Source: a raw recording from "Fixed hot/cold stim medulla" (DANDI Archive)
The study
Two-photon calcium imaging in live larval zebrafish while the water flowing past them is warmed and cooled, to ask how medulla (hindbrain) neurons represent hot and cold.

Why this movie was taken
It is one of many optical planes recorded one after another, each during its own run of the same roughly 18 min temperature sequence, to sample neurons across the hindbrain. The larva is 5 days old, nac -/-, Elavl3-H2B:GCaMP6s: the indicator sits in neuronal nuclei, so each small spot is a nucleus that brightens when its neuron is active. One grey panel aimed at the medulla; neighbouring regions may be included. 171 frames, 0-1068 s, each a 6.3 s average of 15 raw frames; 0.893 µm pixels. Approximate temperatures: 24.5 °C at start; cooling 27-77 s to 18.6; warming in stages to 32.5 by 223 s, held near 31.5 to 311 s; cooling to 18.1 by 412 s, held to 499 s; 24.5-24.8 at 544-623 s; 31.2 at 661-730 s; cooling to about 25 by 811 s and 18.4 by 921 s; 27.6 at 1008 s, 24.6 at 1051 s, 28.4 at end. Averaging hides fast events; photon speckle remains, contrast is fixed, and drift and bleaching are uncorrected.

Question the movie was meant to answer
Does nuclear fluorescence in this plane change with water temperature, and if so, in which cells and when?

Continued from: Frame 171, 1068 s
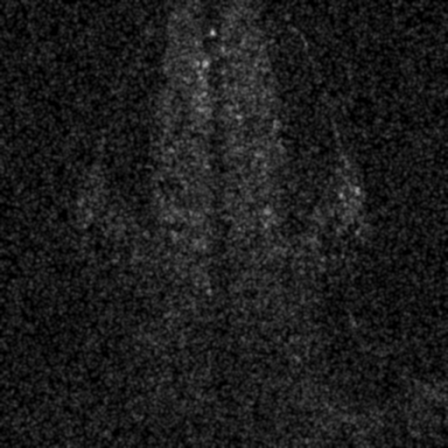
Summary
Cooling recruits hindbrain neurons more strongly and repeatably than heat does. Skin thermosensory neurons probably carry temperature into the hindbrain, where firing neurons admit calcium and their nuclear GCaMP6s brightens with a delay. From a sparse baseline at 0 s, cooling lit nuclei in both columns from 44 s and nearly all cell-rich regions by 75 s; most dimmed by 101 s as the water rewarmed. Heat gave bursts rather than a held response: moderate sets at 214 and 239 s, an unstable hold, and a one-frame burst at 653 s. The second cooling recruited early cells from 333 s and surged at 396-408 s. At a steady 18 °C this decayed to a plateau, clearest in the caudal half, that ended when warming began near 500 s. The third cooling recruited early cells, which fell quiet by 854 s when cooling paused; activity returned from 880 s, peaked at 917-924 s, and again declined in steady cold. By 1068 s the plane was mostly dim. The pattern suggests a strong response late in each cooling plus a weaker sustained cold component, perhaps involving swimming or arousal.

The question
Yes for the population, only partly for single cells. Nuclear fluorescence in this plane changes with temperature, most clearly during cooling: 63-75, 396-415 and 911-930 s show many nuclei brightening in both columns and lateral groups. Separate recordings of two other planes of this fish, and one plane of another fish, surge in the same three cold phases. Early responders in the caudal half, at 333-377 and 754-798 s, brighten before the water is cold, though some of the later gain began in hot water. Heat recruitment is weaker and brief. The losses at constant 18 °C (415-446 and 930-967 s) show that cold-brightened indicator cannot be the main cause. Individual tuning remains uncertain: at 415 s, lateral strands and rostral tissue scarcely seen at 0 or 660 s are sharp, so depth shifts probably inflate the cold signal. Swimming was not shown, and bleaching may weaken later responses.

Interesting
1. A close pair in one column and an isolated cell near the stronger lateral group brightened in all three coolings. In the second and third the pair responded early, near 27-29 °C, and faded when cooling paused, yet both stayed bright in the late second cold hold. They may combine falling-temperature sensitivity with a slower cold response. Confidence is moderate for the pair and lower for the isolated cell, which also appeared at 591 s. Volumetric imaging with varied cooling rates and randomised cold holds would test this.

2. A nucleus at that group's outer edge brightened in two warmings (peaks at 163-170 and 660 s, near 29-31 °C), was faint again at 1068 s, and faded during the hot holds. It was visible across a range of tissue positions and absent in hot-hold frames with similar ones, which favours firing over a returning plane. It may respond to warming and adapt. Confidence is low to moderate. Repeated warming steps with depth registration would test it.

3. The tissue shifts with temperature, by about 5 µm along the body axis between coldest and warmest water, and does so in all three planes of this fish examined. Rewarming also repeatedly blurred the column ends (101, 521, 974-993 s). Thermal expansion of the mount or changed muscle tone could cause this. Confidence is high for the in-plane shift, moderate for the accompanying depth shift and low about the cause. A calcium-insensitive nuclear marker, with and without paralysis, would test this.

